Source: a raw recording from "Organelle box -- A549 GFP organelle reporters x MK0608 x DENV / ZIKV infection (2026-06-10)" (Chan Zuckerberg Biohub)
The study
Live A549 human lung adenocarcinoma cells, each well carrying one GFP organelle marker and one mCherry virus reporter, are filmed with or without dengue or Zika virus, and with MK-0608 (an inhibitor of viral genome replication) or DMSO vehicle.

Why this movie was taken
It is one of 16 fields of the Zika plus 30 uM MK-0608 condition (well D4), to compare with Zika plus DMSO and with uninfected cells with either treatment. Top left: GFP-SEC61B, endoplasmic reticulum (ER). Top right: label-free phase, one plane. Bottom left: mCherry pAL17, the ZIKV translocation sensor; from general knowledge, not the record, such sensors are ER-anchored and move to the nucleus when cut by the viral protease. Bottom right: merge, GFP green, mCherry magenta. Spinning-disk confocal, 0.352 µm per pixel; four frames at 0, 6, 12 and 18 h after the first frame. Filming began a few hours after virus addition; exact delay and dose are not given. GFP is a maximum projection that may miss part of the cell depth. Contrast is fixed, gamma 0.7; bright parts may saturate. Bleaching, drift and focus are uncorrected. Cells may move, divide or detach between frames; fields of one well may overlap and are not independent replicates.

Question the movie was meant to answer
In Zika-exposed cells given MK-0608, do sensor location, ER appearance or the cells themselves change over 18 h, and in which cells?

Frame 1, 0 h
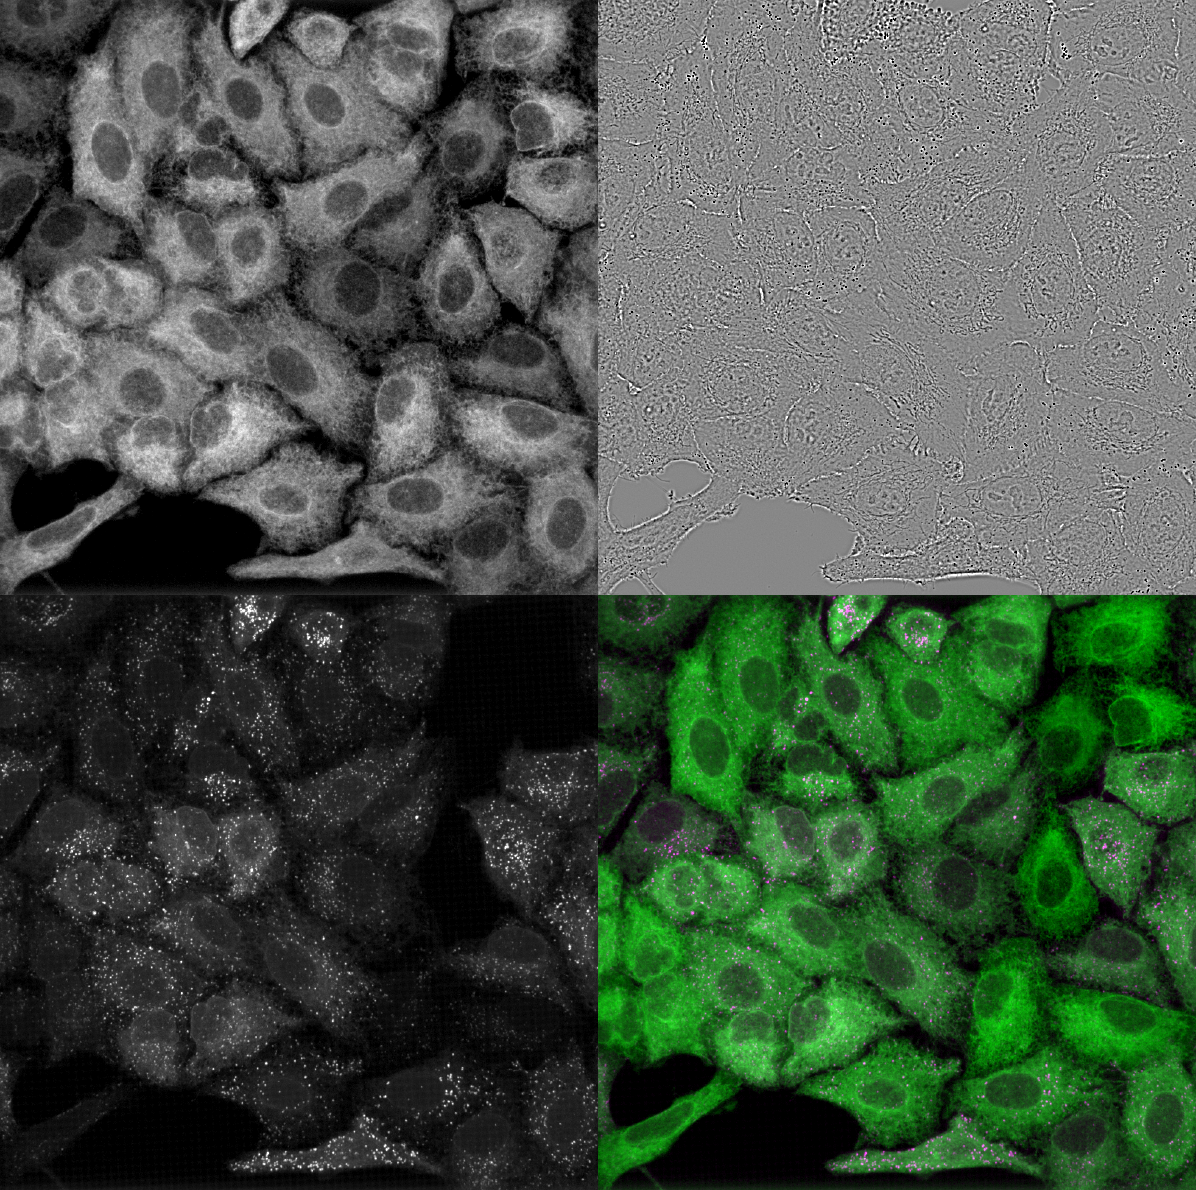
These A549 cells carry the organelle that Zika virus uses as its factory. SEC61B, part of the ER's protein-import channel, marks a membrane network continuous with the nuclear envelope. In other work, Zika's genome is translated at the ER into a polyprotein that the viral NS2B-3 protease helps cut, and replication remodels ER membrane into packed perinuclear compartments. The sensor should stay ER-anchored until that protease releases its mCherry to the nucleus. MK-0608, a nucleoside analogue, should stop the polymerase from copying the genome; incoming RNA could still be translated, but probably into too little protease to trip the sensor.

At this start, a few hours after virus addition, the cells look largely unremodelled. The ER fills the cytoplasm, loosens into a lacy mesh at cell edges and rims dark nuclei; a few cells already have denser ER beside an indented or lobed nucleus, which alone does not indicate infection. The sensor gives a faint ER-like haze and nuclear rim, plus bright cytoplasmic puncta, perhaps aggregates or lysosomal mCherry, and no nucleus clearly outshines its cytoplasm. Several SEC61B-positive cells have almost no sensor, so they cannot report protease. The layer is nearly confluent, spread and attached, with one cell-free gap.

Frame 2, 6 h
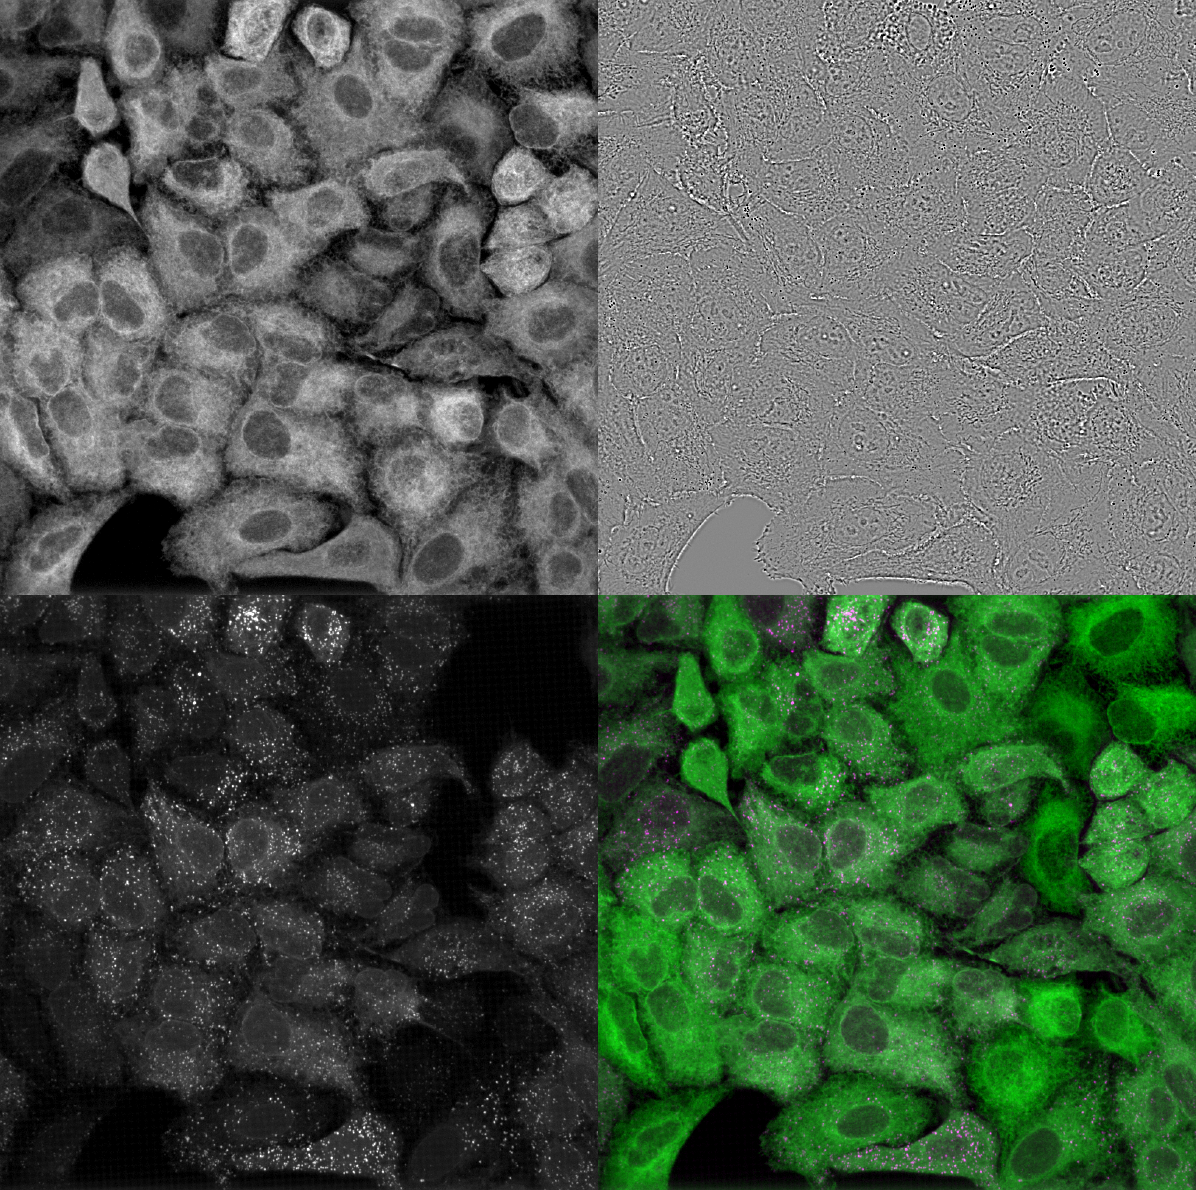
The cells keep growing and moving, with no clear sign that viral protease is active. On one side of the field, two sensor-positive neighbours have been replaced by four smaller, compact cells that also carry the sensor, and near the opposite edge two teardrop-shaped cells stand where one spread cell lay. These are probably daughters of recent divisions, though no mitosis was caught. Cells at the gap have spread or migrated in and narrowed it to about a third of its visible area, so the drug is not visibly halting growth here.

Beside the compact four, a group of smaller cells now occupies ground held at 0 h by a few larger, SEC61B-dim cells, and some have strongly lobed or indented nuclei. Their SEC61B signal is only about half the field's typical level, probably because this group expresses little of the marker. Lobing can precede or be unrelated to infection, so it does not diagnose it.

The sensor remains a cytoplasmic haze, nuclear rim and puncta; even the lobed nuclei are about as bright as their cytoplasm. That fits too little protease to cut it, but could also mean uninfected cells or too early a time, so it does not yet credit MK-0608. The ER still fills most cells as a mesh, denser in compact and teardrop cells probably because they are thicker, and no perinuclear remodelling emerges across the layer.

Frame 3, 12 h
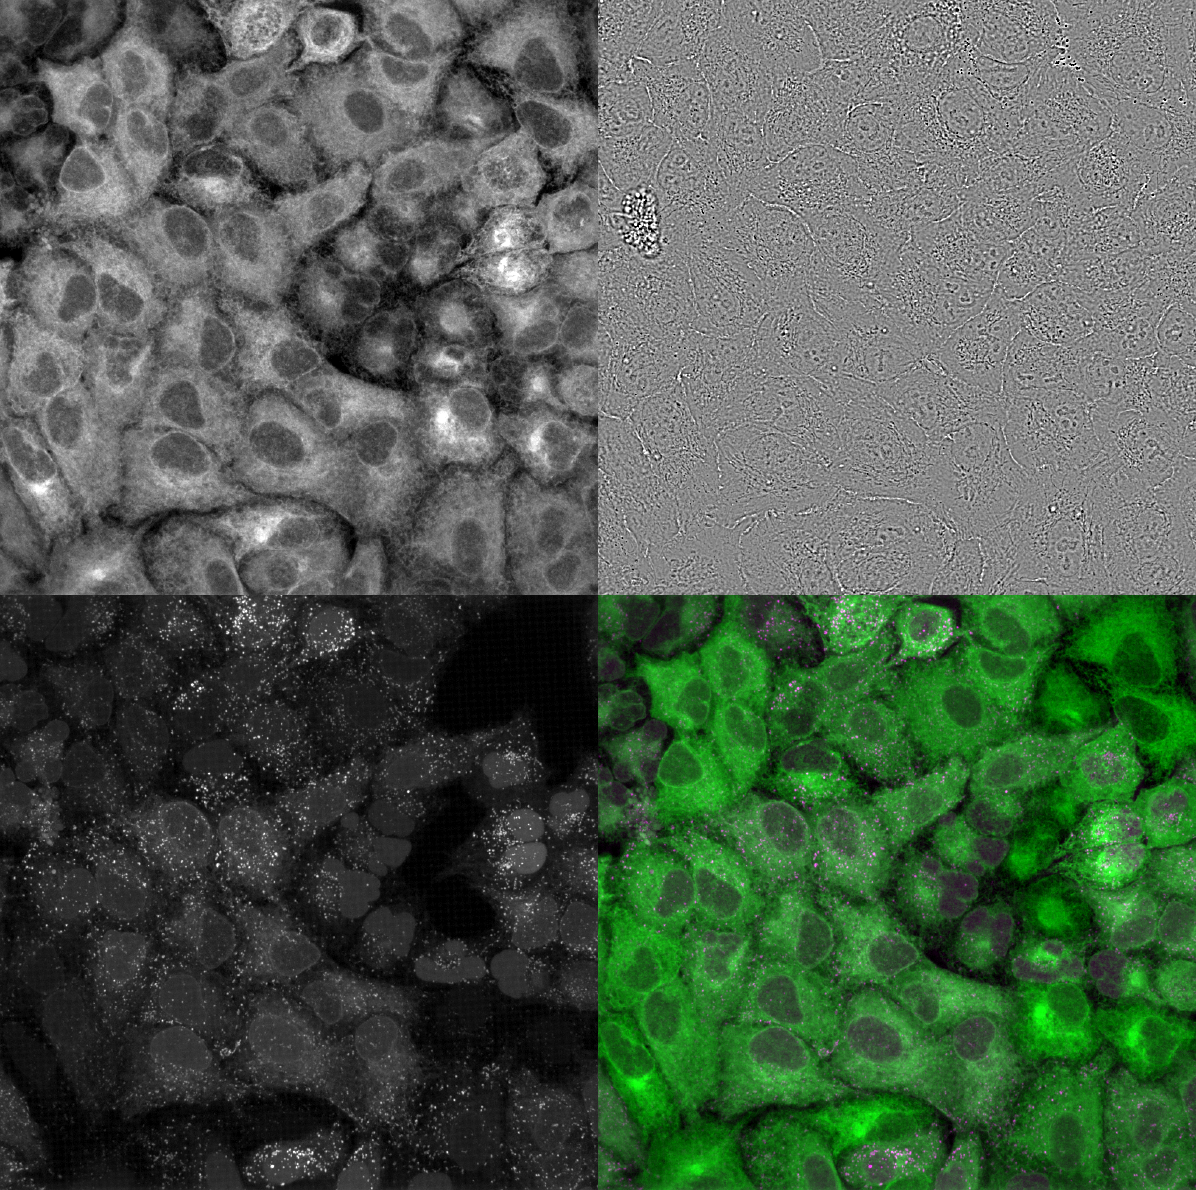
Viral protease now appears active in a subset of cells despite MK-0608. The sensor fills nuclei smoothly and outshines the cytoplasmic haze in the patch of lobed-nucleus cells right of centre, in neighbours at the left edge, in all four compact cells, in one compact cell at the top and in a few at the lower edge, as expected if NS2B-3 has cut it. Many patch and compact cells have also gathered ER into a dense mass against the nucleus. This fits viral remodelling: in other work, Zika thins the ER network and concentrates it in perinuclear replication compartments [PMC10754076]. The patch's sparse peripheral mesh is weaker evidence, because these cells were already dim for SEC61B, with lobed nuclei, at 6 h. Some cells without sensor show similar ER masses, but their protease status is unknown.

Most other cells keep an even ER mesh, and several still have a sensor-marked nuclear rim, so the response is uneven. My 0 h expectation of too little protease fails for the responders. Replication may have begun before the drug acted, or inhibition may be incomplete: in Vero cells the drug's half-maximal dose for Zika ranged from 1.3 to 20 µM by assay [PMC4862633], so 30 µM need not silence every infected cell. Any partial benefit cannot be read from this field alone.

Cells have closed the gap, while one granular, rounded body at the left edge is probably a dying cell.

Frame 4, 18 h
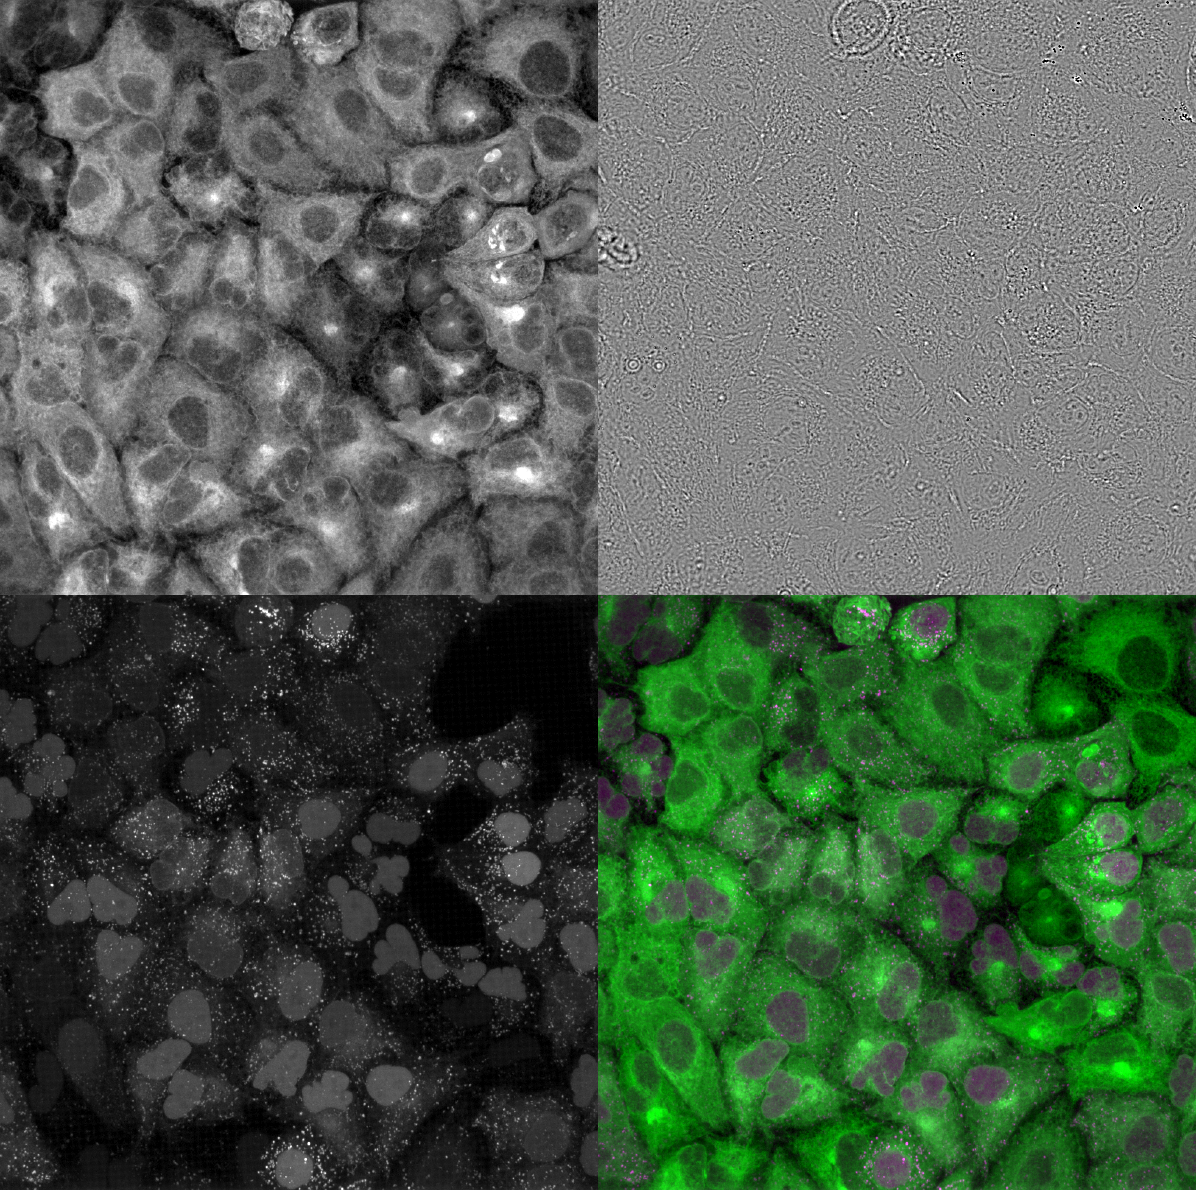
Viral protease activity is now reported by many more cells across the layer. Across the centre and lower field, many cells that had only sensor haze, puncta or a nuclear rim at 12 h now have smooth, bright nuclei; the earlier patch, the left edge and all four compact cells remain positive, and cells in the upper left corner have joined them. Many responders have kidney-shaped or lobed nuclei beside compact ER foci. The membrane has probably been drawn into replication compartments that press on the nucleus, though some patch nuclei were lobed before their sensor moved. In the paired compact cells, diffuse bright ER has condensed into discrete clumps.

Some sensor-poor cells have similar foci, so the sensor itself is unlikely to cause them. Several cells across the upper middle retain even ER and dim nuclei; they may be uninfected, protected or simply later.

The newly positive cells fit incomplete MK-0608 inhibition, but do not prove continued genome copying: cut mCherry probably accumulates in the nucleus, so slow cutting by earlier protease could also become visible late. Staggered first infections or spread between cells could contribute. Whether the drug slowed the rise cannot be judged without DMSO wells.

Most cells remain attached. One compact, granular cell at the top, present since the start, has now rounded up, either dying or entering mitosis, and a rounded body persists at the left edge.

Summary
Zika builds its replication machinery on the ER, where its polyprotein is cut partly by the viral protease NS2B-3. SEC61B shows the ER, and the sensor should release mCherry to the nucleus once that protease acts. At 0 and 6 h, most cells kept an even ER mesh and sensor in haze, nuclear rims and puncta, while they moved, probably divided and narrowed a gap in the layer. One SEC61B-dim group already had some lobed nuclei at 6 h. By 12 h the gap had closed, and sensor filled nuclei in that group, at the left edge, in all four compact cells and in a few others. Many of these cells had dense ER beside the nucleus. By 18 h, nuclear sensor had appeared across much of the centre and lower field and in the upper left corner, with compact ER foci and lobed nuclei in many responders. Upper middle cells largely stayed unchanged. The likely sequence is viral protein build-up, protease activity and ER remodelling despite MK-0608, although the frames are too far apart to order the last two. Most cells stayed attached.

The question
Largely answered for this field. Sensor location changes: no nucleus clearly outshines its cytoplasm at 0 or 6 h, a subset does at 12 h, and many more do at 18 h. ER changes in many of the same cells, from mesh to juxtanuclear masses and foci. Nuclear lobing often accompanies this but is not specific, since it appears before sensor entry and in uninfected fields. Sensor-poor cells with ER foci cannot report protease. Cell loss is slight: one granular body at 12 h and one rounded cell at 18 h. In one uninfected field with each treatment, no comparable rise of smooth nuclear sensor with widespread ER foci occurred, so the changes are probably viral. By one strict measure of bright, smooth nuclei, which misses many early or lobed ones, this field went from 1 at 12 h to 19 at 18 h and a second drug field from 2 to 14, whereas two Zika plus DMSO fields already had 12 and 13 at 12 h and 16 each at 18 h. That suggests the drug delayed rather than prevented protease activity, but it rests on one well per condition and few fields.

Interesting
First, some nuclei positive at 18 h sit in cells whose ER is still fairly even. Protease activity may precede visible ER condensation, or the foci may lie outside the imaged depth. Confidence is low to moderate; filming every 15–30 minutes with full stacks and tracking single cells would test it.

Second, responders cluster, and the four compact cells, probably daughters of two neighbours, are all positive from 12 h. Infection inherited through division, local spread or shared susceptibility could explain this. The clustering is clear but its cause is not; lineage tracking, with neutralizing antibody added after entry, would separate inheritance from spread by released virus.

Third, the remodelled patch cells have dim peripheral SEC61B as well as a bright focus, but they were already at about half the field's typical SEC61B at 6 h, before foci or nuclear sensor, and dim cells held that ground at 0 h. Low expression is therefore the simplest cause of the dimness; ER drawn inward, or marker lost through reduced synthesis or ER-phagy, may add to it. Confidence is moderate; total GFP per tracked cell, a second ER marker, and dsRNA and NS3 staining would distinguish these and show whether the foci are replication sites.

